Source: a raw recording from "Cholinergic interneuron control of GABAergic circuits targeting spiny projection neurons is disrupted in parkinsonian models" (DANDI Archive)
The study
The authors ask how striatal cholinergic interneurons, which release acetylcholine, act on GABAergic interneurons that regulate spiny projection neurons, comparing healthy mice with mouse models of Parkinson's disease.

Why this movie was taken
It is one of many repeated trials collected to measure electrically evoked acetylcholine release in control and Parkinson's-model mice. This is a control mouse (male C57BL/6; mouse 1, slice 2, field 2, trial 1). A live 280 µm sagittal slice of striatum is imaged by two-photon microscopy (920 nm) with GRAB-ACh3.0, a membrane sensor that brightens on binding extracellular acetylcholine. Left: fluorescence, fixed linear contrast. Right: dF/F against the 3 s before the pulse, from -20% (black) to +150% (white). The field is a disc 50 µm across (0.13 µm per raw pixel, enlarged 3x); black corners and central dot are unscanned. The clip has 237 frames over 0-12.12 s, about 0.05 s apart. A single electrical pulse is logged at 4.95 s (about frame 97), from a bipolar electrode outside the field. Three-frame temporal smoothing and spatial smoothing, heavier on the right, limit fine timing and detail; fine flicker is photon noise. Motion and bleaching are uncorrected. No cells or structures are labelled. The recording was not chosen for its content and may be uneventful.

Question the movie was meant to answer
Does the acetylcholine sensor signal change around a single electrical pulse in control striatum, and if so when, where, by how much and for how long?

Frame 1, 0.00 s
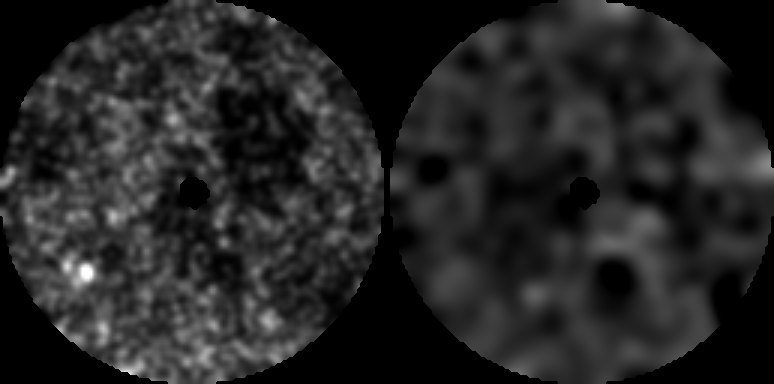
This patch of striatal neuropil is at rest, about 5 s before the pulse. The striatum is mostly GABAergic spiny projection neurons. The sparse cholinergic interneurons, a percent or two of its cells, supply most of its acetylcholine through dense, branching axons. In slices these interneurons often fire spontaneously, and acetylcholinesterase clears what they release, so ambient acetylcholine reflects release against breakdown. GRAB-ACh3.0, built on a muscarinic receptor, reports acetylcholine outside the membrane that carries it, not the firing of any one cell.

The sensor gives a dim, fine-grained signal through most of the field, as expected from membranes of densely packed processes too thin to resolve. A darker area roughly 10-15 µm across is probably a cell body, perhaps a spiny neuron, that excludes sensor-bearing neuropil. The small bright spot could be a sensor aggregate or autofluorescent lipofuscin. The dF/F map stays mostly near baseline; its scattered patches are within what photon noise would produce and do not establish local release.

The single pulse will probably excite cholinergic axons directly, and perhaps other fibres that recruit them. The test is whether acetylcholine then rises, how evenly, and how fast it is cleared.

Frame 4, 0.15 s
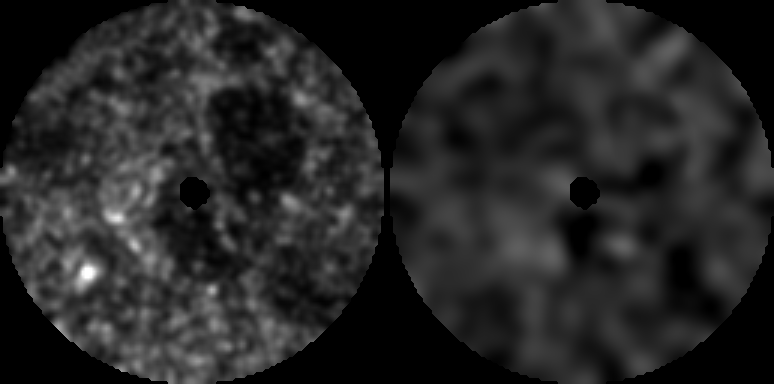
The striatal patch stays at rest, with no sign of coordinated acetylcholine release over these 150 ms. The dF/F map sits evenly about 7% above the later baseline, and its patches rearrange without spreading or persisting as a field-wide rise. The low spot beside the centre falls over dim tissue, where little baseline sensor signal makes the ratio unreliable, so it is not evidence that acetylcholine has fallen there.

The unlabelled dark profile looks sharper against the surrounding neuropil, and a rounded, brighter-edged profile is faintly suggested on the other side of the centre. Neither differs from its surroundings by more than the noise, and cells do not reshape this fast; the very first frame is simply noisier because smoothing has no earlier frame to draw on.

The dark profile is about 12 by 15 µm, taking the field as 50 µm across. That suits the cell body of a spiny neuron or another interneuron, although nothing here labels it.

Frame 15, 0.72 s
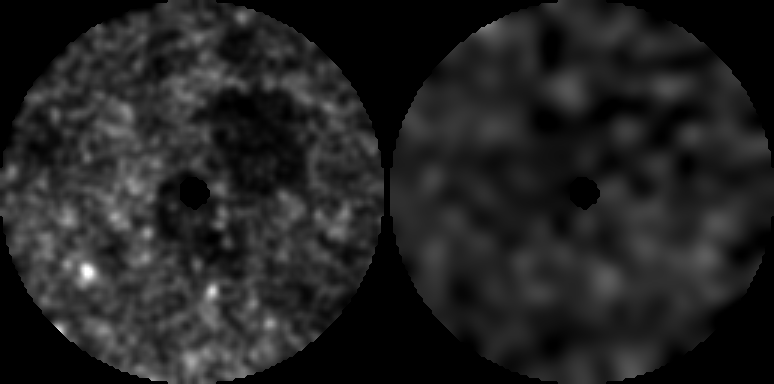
The striatal tissue is still at rest, with no coordinated acetylcholine release between 0.15 and 0.72 s. Patches in the dF/F map appear and vanish without holding their place or spreading, so they give no evidence of release sites. Beneath them the whole field dims slightly but measurably, from about 9% above the later baseline near 0.3 s to 3-4% at 0.72 s. Other control trials show the same early fall, so early bleaching or another effect of starting the laser scan is likelier than falling ambient acetylcholine, though the sensor alone cannot separate them.

The large dark profile keeps its place and outline, as does the dimmer area beside the centre, so both are probably real structures holding little sensor, such as cell bodies. The bright spot also stays put and gives no matching dF/F signal, which fits an aggregate or lipofuscin better than pulsed release. The rounded, bright-edged profile has no clear outline here, so its nature stays open.

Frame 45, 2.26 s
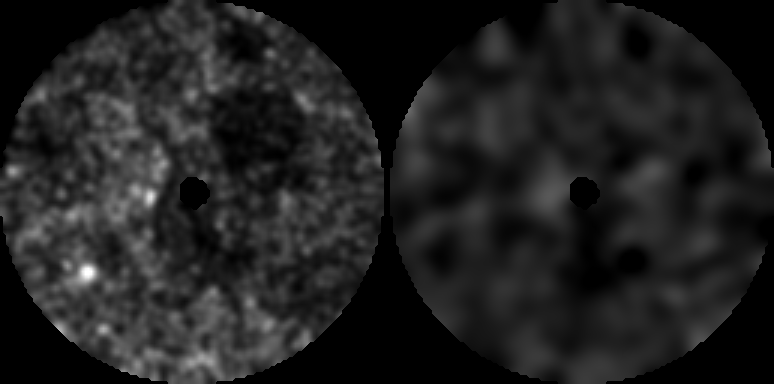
Acetylcholine around these processes shows no coordinated change through 2.26 s. The cholinergic interneurons may be firing, but scattered, unsynchronised spikes would add little to a field-wide average. A synchronous burst should lift the sensor across much of the neuropil, and none appears. Acetylcholine could still be present at a steady level, because dF/F reports only departures from baseline.

The dF/F patches lose their pattern within about 0.1 s, no longer than the temporal smoothing alone would hold them, so they look like photon noise rather than release sites. A very brief, weak local release could still hide among them. The brighter flecks beside the dim central area at 2.26 s have not yet shown persistence, and the low dF/F at one edge at 2.00 s has recovered.

The slight early dimming continues and then levels off: the field average falls from 3-4% at 0.72 s to near zero by about 1.8 s. Its evenness across bright and dim tissue fits bleaching or a start-of-scan effect better than a local loss of acetylcholine, but a fall in ambient acetylcholine is not excluded. The large dark profile and the persistent bright spot remain in place, so the tissue has not drifted appreciably.

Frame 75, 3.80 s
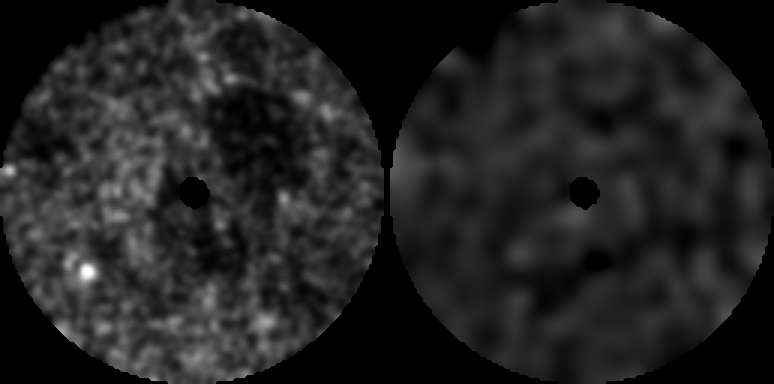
Acetylcholine around these processes still shows no coordinated change through 3.80 s, about 1.15 s before the pulse. Striatal cholinergic interneurons in slices typically fire at a few spikes per second, so some may well have fired during this stretch. Their release is probably too small, scattered or quickly broken down by acetylcholinesterase to stand out from photon noise here, but silent axons would look the same.

The flecks beside the dim central area at 2.26 s were gone by 2.52 s, which argues against a release site there, and later patches were just as brief. The large dark profile and the bright spot hold their places, so the tissue remains steady.

This interval falls within the 3 s used as the dF/F baseline, so its average sits near zero by construction. Flatness therefore shows that no large transient occurred, but says nothing about the absolute level of ambient acetylcholine.

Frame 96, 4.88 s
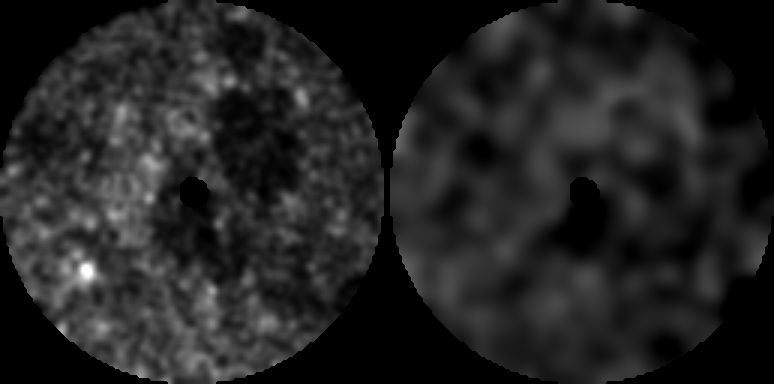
The striatal patch reaches the eve of the pulse with no coordinated acetylcholine release: through 4.83 s, dF/F is patchy around baseline. Local bright patches, such as the elongated one beside the central area at 4.31 s, are gone by the next view and last no longer than smoothed photon noise.

At 4.88 s, about 70 ms before the logged stimulus, the field average edges up by about 4%, slightly beyond its usual frame-to-frame wobble, with faint lifts over neuropil and a dip over the dim central area. That dip sits where sparse sensor makes the ratio unstable. Temporal smoothing blends in part of the next frame, which spans the pulse, so this small lift is probably borrowed from after the stimulus rather than release before it. Only persistence and growth would make it the start of release.

The large dark profile and bright spot have not moved. The tissue therefore enters stimulation stable, and a later rise shared across the neuropil would be hard to attribute to drift.

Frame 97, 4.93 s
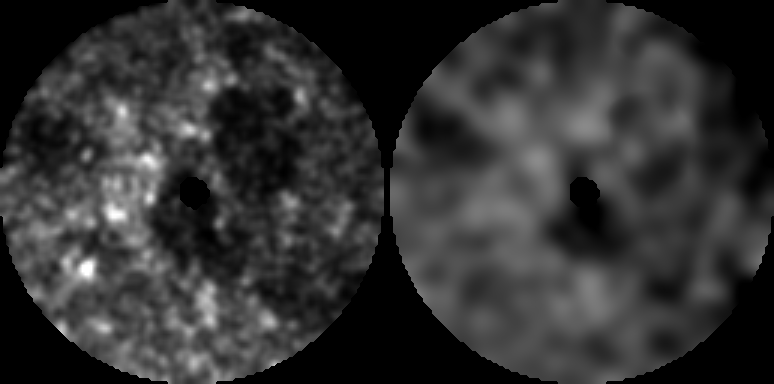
Acetylcholine now appears to be rising together across much of the neuropil, the first shared change in this recording. Within one frame, average dF/F climbs from about 4% to 23%, reaching 40-50% in the stronger areas, and the fluorescence brightens in the same tissue, most clearly beside the centre on the bright spot's side. Such breadth fits many cholinergic varicosities releasing nearly at once rather than one active site.

The label precedes the logged pulse by about 20 ms, but this frame probably lasts until 4.98 s and smoothing mixes in the next one, so this is probably the leading edge of evoked release, not spontaneous release before it. The faint lift at 4.88 s was probably its first trace.

Tissue 6-12 µm from the centre is already near 39% while the rim is near 19%. Other control trials rise centre-first in the same way, so this probably reflects the order in which each frame is scanned rather than acetylcholine spreading outward. The neuropil beyond the large dark profile has not risen yet.

The dim central area and a smaller dark patch near the edge stay low, as expected where little sensor-bearing membrane is present. The large dark profile and bright spot have not moved, making drift an unlikely cause. Persistence will be the test.

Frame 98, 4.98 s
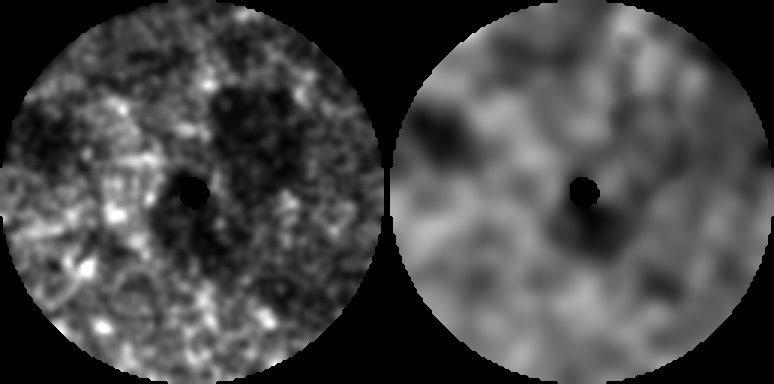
Acetylcholine keeps building up across the neuropil, so the lift at 4.93 s passes its first test: it has grown, and over the same broad territory. Average dF/F has doubled to about 48%, with most tissue between 20 and 75% and the strongest patches approaching 90-100%, and the fluorescence brightens there too. The pulse has probably fired many cholinergic axons together. Calcium-triggered release takes only milliseconds, so much of this climb probably reflects GRAB-ACh3.0 binding and brightening, along with the temporal smoothing, rather than continuing release.

The rise is shared but uneven: neuropil on the bright spot's side and below the centre leads, while tissue beyond the large dark profile lags at about 24%, roughly half the rest of the rim. Denser varicosities, more sensor or noise could each explain that. No travelling front of acetylcholine can be shown, because the centre-first order matches the scan.

Fine structures brighten within the neuropil: a thin process near the edge on the bright spot's side more than doubles, and a short process running from the bright spot becomes visible. These are probably neurites carrying sensor, not identified cholinergic axons. The bright spot already saturates the display, so its fluorescence cannot show whether it responds. The dim central area and the dark patch near the edge stay low, probably because they hold little responsive membrane.

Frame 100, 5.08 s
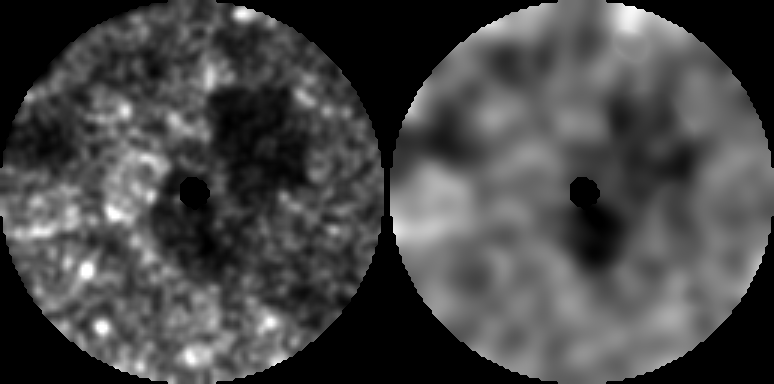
Acetylcholine signalling peaks and begins to turn: average dF/F reaches about 56% at 5.03 s, with most tissue between 20 and 85%, then slips to 49% at 5.08 s. There is a crest rather than a plateau. Free acetylcholine was probably already falling before the sensor peaked, because GRAB-ACh3.0 takes time to bind and release its ligand and so hides the first clearance.

The neuropil beyond the large dark profile, which lagged at 4.98 s, has caught up to about 55%. Its delay was therefore noise or slightly slower local build-up, rather than an absence of cholinergic input. The neuropil near the edge on the bright spot's side stays among the strongest, near 95-100%, and the thin process within it peaks higher still, so that unevenness is probably real. A small bright patch at another edge climbs to about 130% over several frames and is brighter in the fluorescence too, so it may also be a real strong response.

The large dark profile now stands out as a weakly responding area within responding tissue, near 10-20%, and the dim central area does not respond at all. Both fit cell bodies whose interiors hold little sensor, which strengthens the earlier reading, though neither is labelled.

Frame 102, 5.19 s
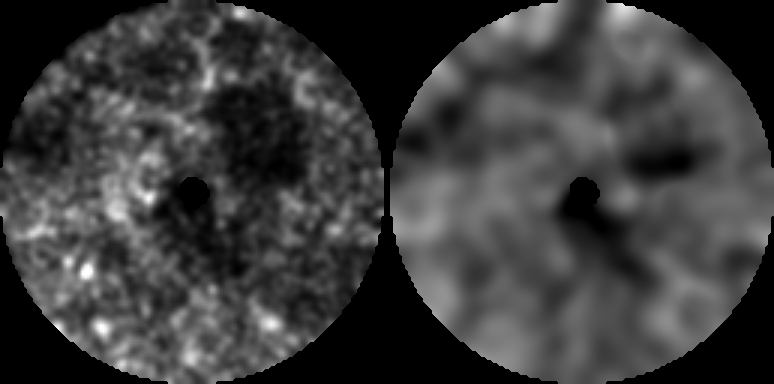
The acetylcholine response is decaying: average dF/F falls from 49% at 5.08 s to 35% at 5.19 s, and the fluorescence dims with it. Because the decline is broad, it probably reflects acetylcholinesterase and diffusion clearing transmitter after brief, synchronous release, with bound GRAB-ACh3.0 lagging behind. More than half the peak signal remains, so this is only the first part of recovery.

The strong neuropil near the edge on the bright spot's side dims too, from about 90% to 60%, but keeps its lead of roughly one and a half times the field average. Denser varicosities or more responsive membrane could sustain that lead without any continued release. The dips over the dim central area and part of the large dark profile change shape as their surroundings fall. Little sensor there makes the ratio unstable, so they do not show acetylcholine falling below rest. Both dark areas hold their places in the fluorescence, making gross drift an unlikely cause of the dimming.

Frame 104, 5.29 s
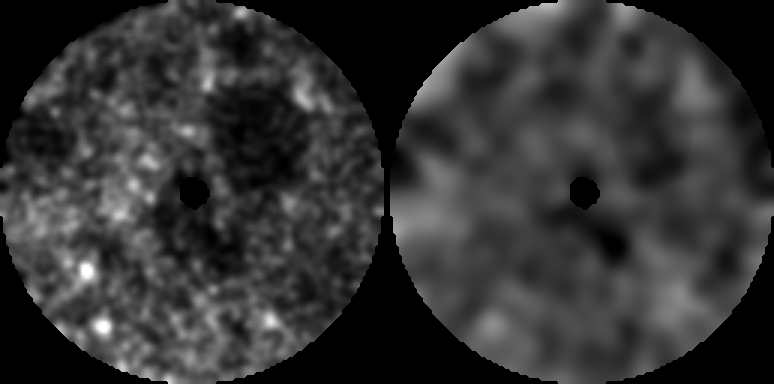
Acetylcholine signalling keeps decaying across the neuropil. Average dF/F falls through 30% at 5.24 s to 24% at 5.29 s, and the fluorescence dims with it, so half of the 5.03 s peak is lost by about 5.25 s, roughly 220 ms later. The drop is widespread, as expected if transmitter is cleared locally around many varicosities and no further large release follows the pulse. In mouse striatal slices, a drug that inhibits acetylcholinesterase prolongs GRAB-ACh3.0 transients without raising their single-pulse peak [PMC13449880], so the enzyme is a good candidate here, though this trial does not test it.

Sensor unbinding also slows the signal, so this half-time is not acetylcholine's true lifetime. It is unlikely to be the whole limit: the same sensor lost half its response in about 100 ms in another control trial.

The dip over the large dark profile becomes shallower while its surroundings dim, supporting unstable ratios there. Recovery is uneven in the neuropil. The strong area near the edge on the bright spot's side is still near 55%, and a compact bright punctum about 8 µm from the bright spot stays almost at its peak. These are the first hints that some sites dim more slowly.

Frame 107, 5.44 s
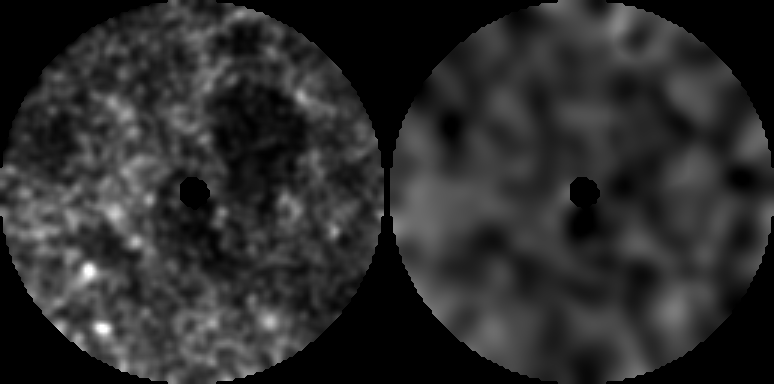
Acetylcholine signalling continues to recover, more gradually than just after the peak: average dF/F eases from 24% at 5.29 s to 15% at 5.44 s. The shrinking steps fit an exponential decay with a time constant near 0.3 s, as transmitter is cleared and less bound GRAB-ACh3.0 remains to release its ligand. No second rise appears, so neither the axons nor any recruited circuit produces a detectable further burst.

The decay is not uniform. A punctum about 2 µm across, some 8 µm from the bright spot, still holds about 70% at 5.44 s, close to its peak, while the field has lost three quarters of its response. The neuropil near the edge on the bright spot's side holds about 45%, and an area near the edge below the large dark profile 30-40%, both well above their own pre-pulse noise. Slower local clearance, denser release or tighter-held ligand could each explain that, and a small focal shift may flatter the punctum; one trial cannot choose.

Elsewhere the map breaks into patches as the shared response approaches the noise. The dip over the dim central area shifts while the dark area itself stays put, again pointing to an unstable ratio.

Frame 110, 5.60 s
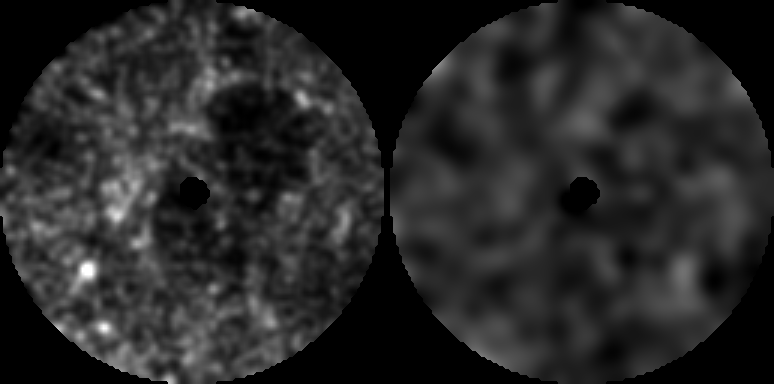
Acetylcholine signalling is most of the way back to rest about 650 ms after the pulse: average dF/F slips from 15% at 5.44 s to 10% at 5.60 s. The remaining fall is small and gradual, as expected when most free transmitter is gone and the last bound GRAB-ACh3.0 is letting go. Single patches now flicker as much as that, but the field average is still clearly above rest, so recovery is not complete.

The slower sites now give way too. The punctum near the bright spot drops from about 70% to 40%, and the neuropil near the edge on that side from about 45% to 20%, still roughly twice the field average. Their delayed fall argues against a permanent brightening, and fits local transmitter or bound sensor lasting a few hundred milliseconds longer there. A small patch between the centre and the large dark profile stays raised through most of the interval, matching a short bright streak in the fluorescence. It could be sensor-bearing membrane along a process, but smoothing prolongs noise, so it is not evidence of continuing release. No second shared rise appears, so the axons give no sign of synchronous rebound firing so far.

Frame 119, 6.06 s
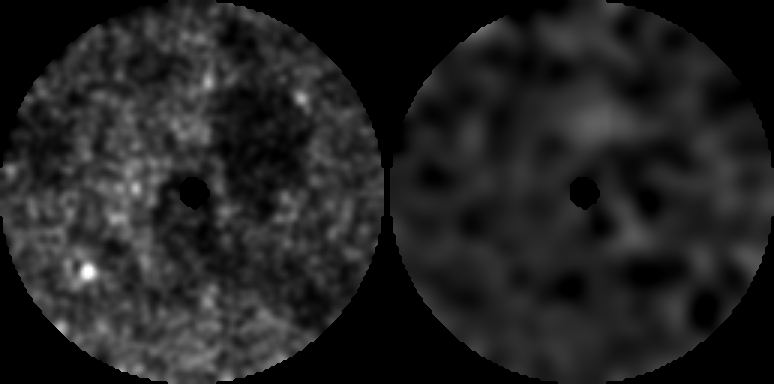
Acetylcholine signalling has essentially returned to rest by 6.06 s, about 1.1 s after the pulse. Average dF/F slips from 10% to 2-3%, passing a tenth of its peak near 5.85 s, and the neuropil no longer shows a shared lift that stands clear of flicker. The evoked transmitter has probably been cleared, largely by acetylcholinesterase, and most GRAB-ACh3.0 has let go. The slow punctum near the bright spot also reaches baseline, at about 5.9 s. No second shared rise appears, so the axons still give no sign of synchronous rebound firing.

One raised patch near the edge, across the field from the bright spot, lasts from 5.60 to about 5.93 s, longer than smoothing alone should hold it. It lies beside the neuropil that was already recovering slowly, so a little lingering acetylcholine is possible. It also wanders over dim, sensor-poor tissue, where an unstable ratio or slight focal shift could do the same, and by 6.06 s it is gone. The patches beside the centre at 5.91-5.96 s are briefer still and do not establish local release.

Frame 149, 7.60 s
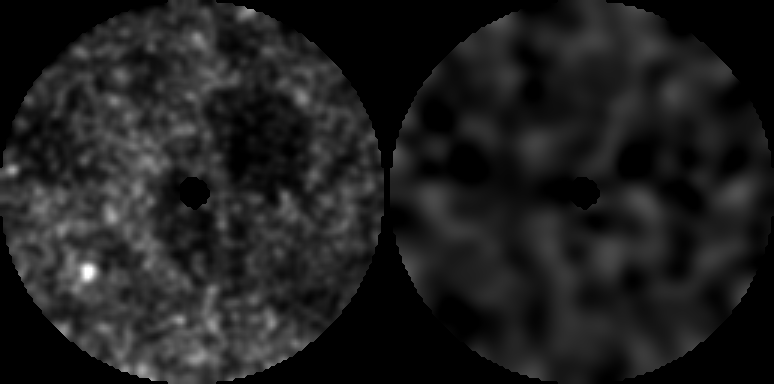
Acetylcholine signalling stays at rest from 6.06 to 7.60 s, about 2.65 s after the pulse. Typical dF/F remains within a few percent of baseline, so the evoked rise has left no lasting plateau large enough to see. The neuropil shows neither a second shared rise nor a sustained shared dip. In other work, cholinergic interneurons can pause after synchronous activation, partly through dopamine acting on D2 receptors. A pause here could be hidden if ambient acetylcholine binds little sensor, so the flat signal does not show that firing continued.

The raised patch near the edge across the field at 7.09 s matches a brighter streak in the fluorescence, but both have faded by 7.34 s, so they do not establish spontaneous release. Dips over the sensor-poor dark areas keep changing shape, again suggesting unstable ratios. The large dark profile and bright spot hold their places, and neuropil brightness shows no clear bleaching or damage after stimulation.

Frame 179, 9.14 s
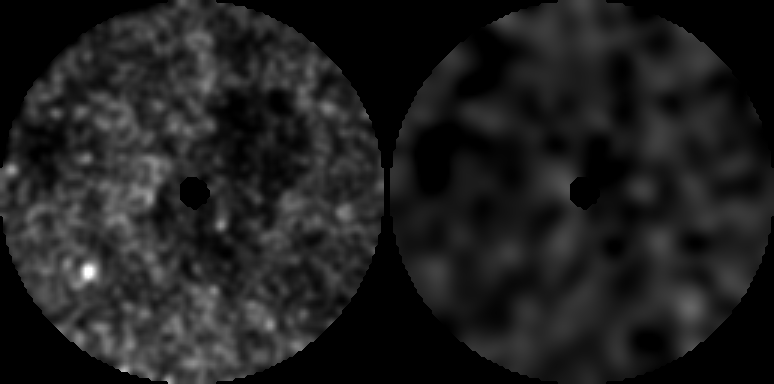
Acetylcholine signalling stays at rest from 7.60 to 9.14 s, about 4.2 s after the pulse, with typical dF/F still within a few percent of baseline and no shared rise or dip across the neuropil. The evoked release therefore remains a single transient, with no late rebound large enough to detect.

A rounded raised patch in the neuropil near the edge, below the large dark profile, appears at 7.86 s but breaks up by 8.11 s, so it does not establish local release. Dips keep returning over the dim area beside the centre and the dark patch near the edge, where sparse sensor makes the ratio unstable.

A quiet signal does not mean the terminals are fully ready to release again. In other work, muscarinic autoreceptors and short-term depression reduce striatal acetylcholine release for a time after a pulse; only a second pulse could test that here.

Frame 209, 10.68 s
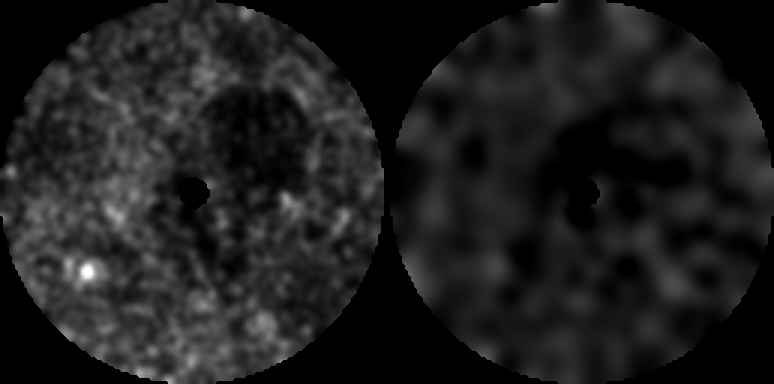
Acetylcholine signalling stays at rest from 9.14 to 10.68 s, about 5.7 s after the pulse, with no shared rise and no abrupt dip across the neuropil. Average dF/F eases very slowly to about 2% below baseline. That pace, a fraction of a percent per second, fits bleaching better than a change in release, though the sensor alone cannot exclude a slow fall in ambient acetylcholine. Any cholinergic firing is still too scattered, or its transmitter too quickly broken down, to detect here. A raised band reaching the edge beyond the large dark profile at 9.91 s is gone by 10.17 s, so it does not establish spontaneous release.

At 10.68 s a broad dip covers part of the large dark profile and extends to the centre, and the profile's border looks rounder. The dip is about twice the usual noise of this sensor-poor area and its contrast with the neuropil is within its normal range, so noise explains both, with a slight focal shift possible. A real drop in ambient acetylcholine should instead dim the surrounding neuropil by a similar share, which it does not.

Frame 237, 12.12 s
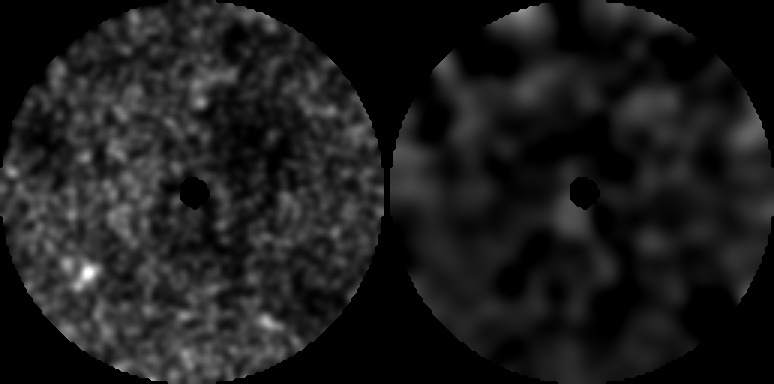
Acetylcholine signalling stays at rest to the end of the recording at 12.12 s, about 7.2 s after the pulse, with no shared rise or abrupt dip across the neuropil. The field average continues its slow slide to 3-4% below baseline, probably mild bleaching. The map is patchier in the last frame, with lifts beside the centre and near the edges. Smoothing probably has fewer frames to average there, and no later frame can test persistence, so this is not evidence of release.

The broad dip over the large dark profile at 10.68 s is gone by about 10.84 s, so that change was brief, as noise in sensor-poor tissue would be, and not a lasting fall in acetylcholine.

Over the whole trial, one pulse evoked one widespread transient: average sensor signal peaked near 56% at 5.03 s, lost half by about 5.25 s and was near baseline within about 1.1 s, with a few sites dimming more slowly. That fits synchronous release followed by rapid clearance, probably by acetylcholinesterase and diffusion, though neither spike dependence nor the enzyme's role was tested here.

